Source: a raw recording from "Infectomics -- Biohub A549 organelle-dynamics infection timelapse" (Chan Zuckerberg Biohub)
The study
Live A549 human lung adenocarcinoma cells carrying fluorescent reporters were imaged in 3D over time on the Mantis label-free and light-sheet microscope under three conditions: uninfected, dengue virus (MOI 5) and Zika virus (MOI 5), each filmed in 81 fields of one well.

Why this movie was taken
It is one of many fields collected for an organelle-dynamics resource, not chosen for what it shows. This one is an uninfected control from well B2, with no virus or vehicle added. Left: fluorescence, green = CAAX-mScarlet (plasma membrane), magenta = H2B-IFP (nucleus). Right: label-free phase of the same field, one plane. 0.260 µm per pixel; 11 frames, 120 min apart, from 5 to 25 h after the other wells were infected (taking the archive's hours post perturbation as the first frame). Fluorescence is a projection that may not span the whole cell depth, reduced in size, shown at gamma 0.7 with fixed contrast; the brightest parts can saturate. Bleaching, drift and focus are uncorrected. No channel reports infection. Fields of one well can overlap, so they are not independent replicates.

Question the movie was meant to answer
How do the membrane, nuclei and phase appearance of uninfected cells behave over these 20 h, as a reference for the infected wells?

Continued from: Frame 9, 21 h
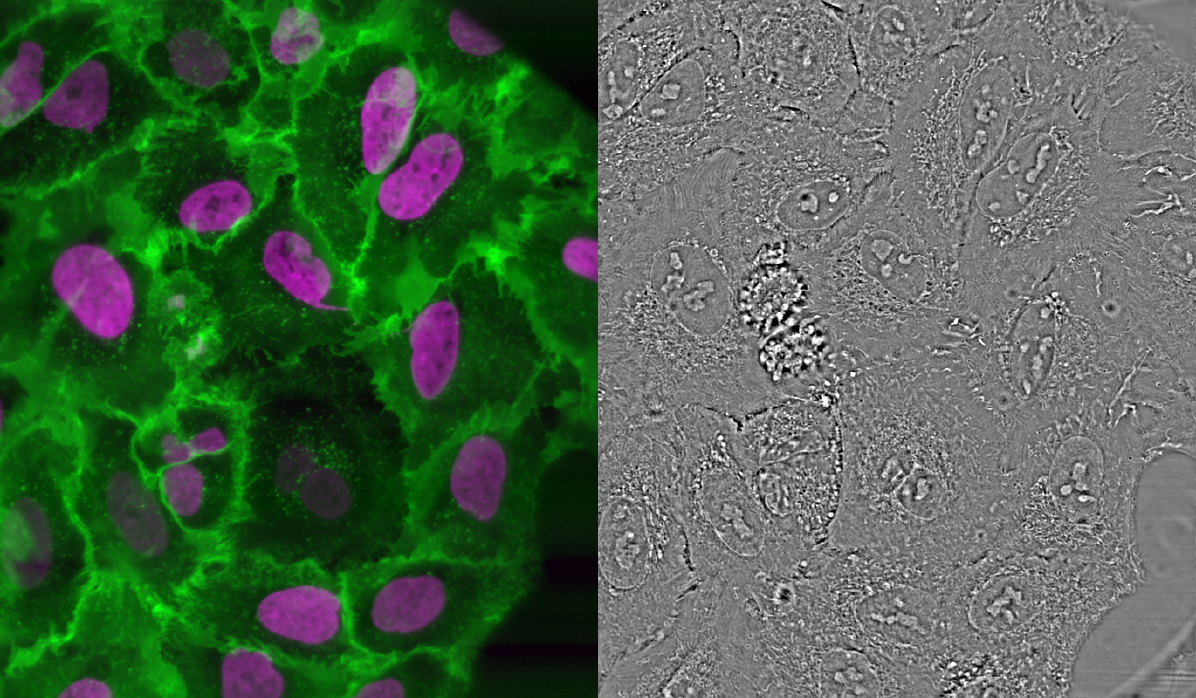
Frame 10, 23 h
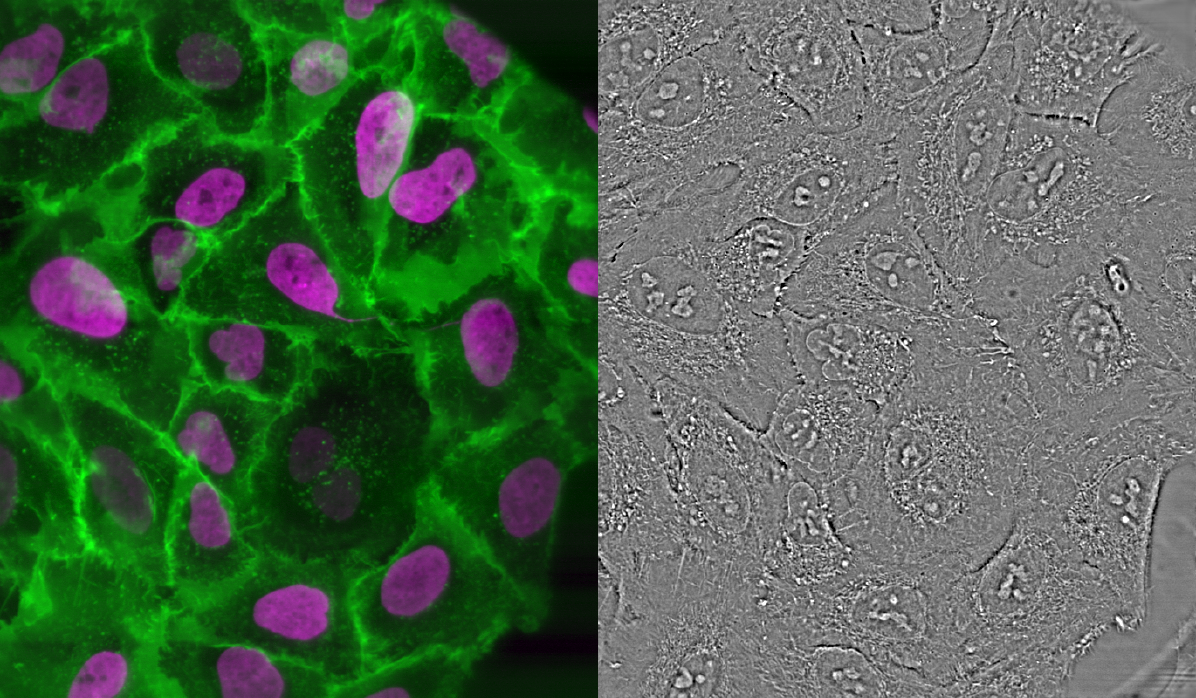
Both suspected divisions now have a convincing outcome: two pairs of daughter cells are flattening back into the sheet. The rough bodies have given way to two spread cells with intact nuclei, one wedged between older neighbours and one nearer the binucleate cell. Fragmenting death is therefore very unlikely, and the scraps of H2B were probably chromatin lying mostly outside the projection. In the pair below, both nuclei have enlarged, and the upper one's separate lobes have become a single irregular nucleus with nucleoli, which fits chromatin decondensation and nuclear reassembly. All four nuclei, at roughly 160-190 µm², remain smaller than most neighbours, as expected early in G1, and CAAX outlines new contacts around them.

The suspected sisters are crawling apart again, to about 50 µm between nuclear centres, and their chromatin bridge is stretching with them. An H2B thread leaves each nucleus and the two point at each other, with the bead between and only a short undetected stretch. The binucleate cell remains undivided.

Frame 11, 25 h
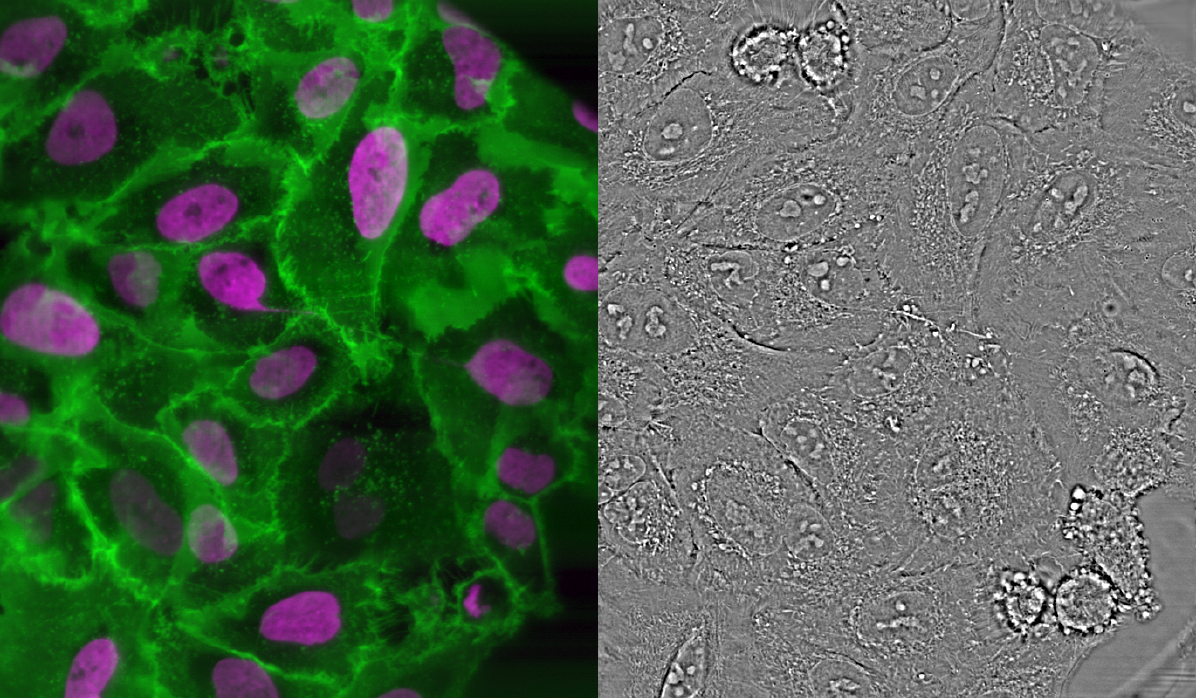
Three more cells have probably divided in this interval, so the uninfected sheet is still proliferating at 25 h. The dim-nucleus cell at the top has given way to two rounded, rough bodies in phase with only scraps of H2B. The cell at the lower free edge has become a similar pair, with a compact crescent of H2B in one body. The earlier rough pair became two spread cells, so newly separated daughters are likelier than death, though their fate is unseen. Just above the lower pair, one nucleus has been replaced by two smaller ones beneath a still rough, thick surface; they carry similar H2B and together match the nucleus they replace, as expected as daughters re-form nuclei. As these edge cells rounded, the taut margin collapsed.

The earlier daughters keep maturing: the indented nucleus of one is now a smooth oval. The suspected sisters have crawled to about 75 µm apart, yet a faint H2B thread with its bead can still be followed nearly end to end between them, so the bridge has probably stretched rather than broken. In other cell lines such bridges typically last about 10 h after mitosis, and their breakage needs stretching by actomyosin forces (PMC7347108); this one has been visible for 16 h. The binucleate cell stayed undivided throughout.

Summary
Uninfected A549 cells form a flat sheet by balancing protrusion, adhesion and pulling on neighbours. CAAX-mScarlet marked ruffled edges and contacts that kept being remade. Cells covered gaps by 7 h, pulled open new ones by 9–11 h, and had knitted most of the interior together by 17 h. Nuclei were squeezed and recovered as neighbours slid past: one folded at 11 h was a smooth oval by 15 h.

Proliferation was most evident late. After a probable pair of daughters at 5 h and a possible mitosis cut off by the field edge at 7 h, two cells had probably divided by 21 h, with daughters spreading by 23 h. Three more probable divisions appeared at 25 h, when the rounding of edge cells disrupted the free margin. No mitotic plate was caught, so division is inferred from paired cells and their outcomes; in two cases the paired nuclei's H2B was evenly split and matched the nucleus they replaced. A binucleate cell stayed undivided throughout. Two suspected sisters carried a chromatin thread from 9 h to 25 h while their nuclei moved from about 77 µm apart to 40 µm and back to 75 µm. No cell death was established.

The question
The movie answers it partly. Membrane contacts and free edges turn over continually (5–15 h), interphase nuclei move, turn and deform reversibly while keeping nucleoli (11, 15 and 19 h), and phase keeps granular cytoplasm with clear nucleoli in spread cells to 25 h. Rounded, rough bodies also occur without virus (5, 21 and 25 h), and those at 21 h resolved into spread cells by 23 h, so rounding alone should not be scored as infection or death. One field cannot give rates and two-hour sampling misses mitosis. H2B dims most between 5 and 7 h, and does so in other fields of the well, so it is probably bleaching or acquisition. The fate of the 25 h pairs is unseen, and differences from infected wells need those movies.

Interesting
1. Two nuclei shared an H2B thread with a persistent bead from 9 h to 25 h, nearly unbroken at 11 and 17 h. This is probably a chromatin bridge outlasting mitosis. Its middle was undetected at 13 h but the thread was traceable again by 15 h, so I am fairly confident it did not break; its origin is unseen. In other cell lines bridges last about 10 h and break when stretched by actomyosin forces (PMC7347108). Faster full-depth imaging with lamin, BAF, cGAS and 53BP1 reporters, with and without myosin inhibition, would test this.

2. The binucleate cell never divided, and its CAAX puncta stayed near the nuclei, with medians of about 10–12 µm from the nearest nuclear centre, as the cell spread. It may be in a tetraploid arrest, but 20 h could simply be too short. The puncta are probably a stable pool of endosomes. A cell-cycle reporter, p21 staining and Rab5, Rab7 or LAMP1 markers would distinguish these possibilities.

3. Five of six probable completed divisions appeared from 21 h. Another control field of the same well shows dividing pairs already at 17 h, so this timing may be chance rather than recovery after plating or partial synchrony; confidence is low. Counting divisions across all control fields, allowing for overlap, and adding EdU pulses would test it.

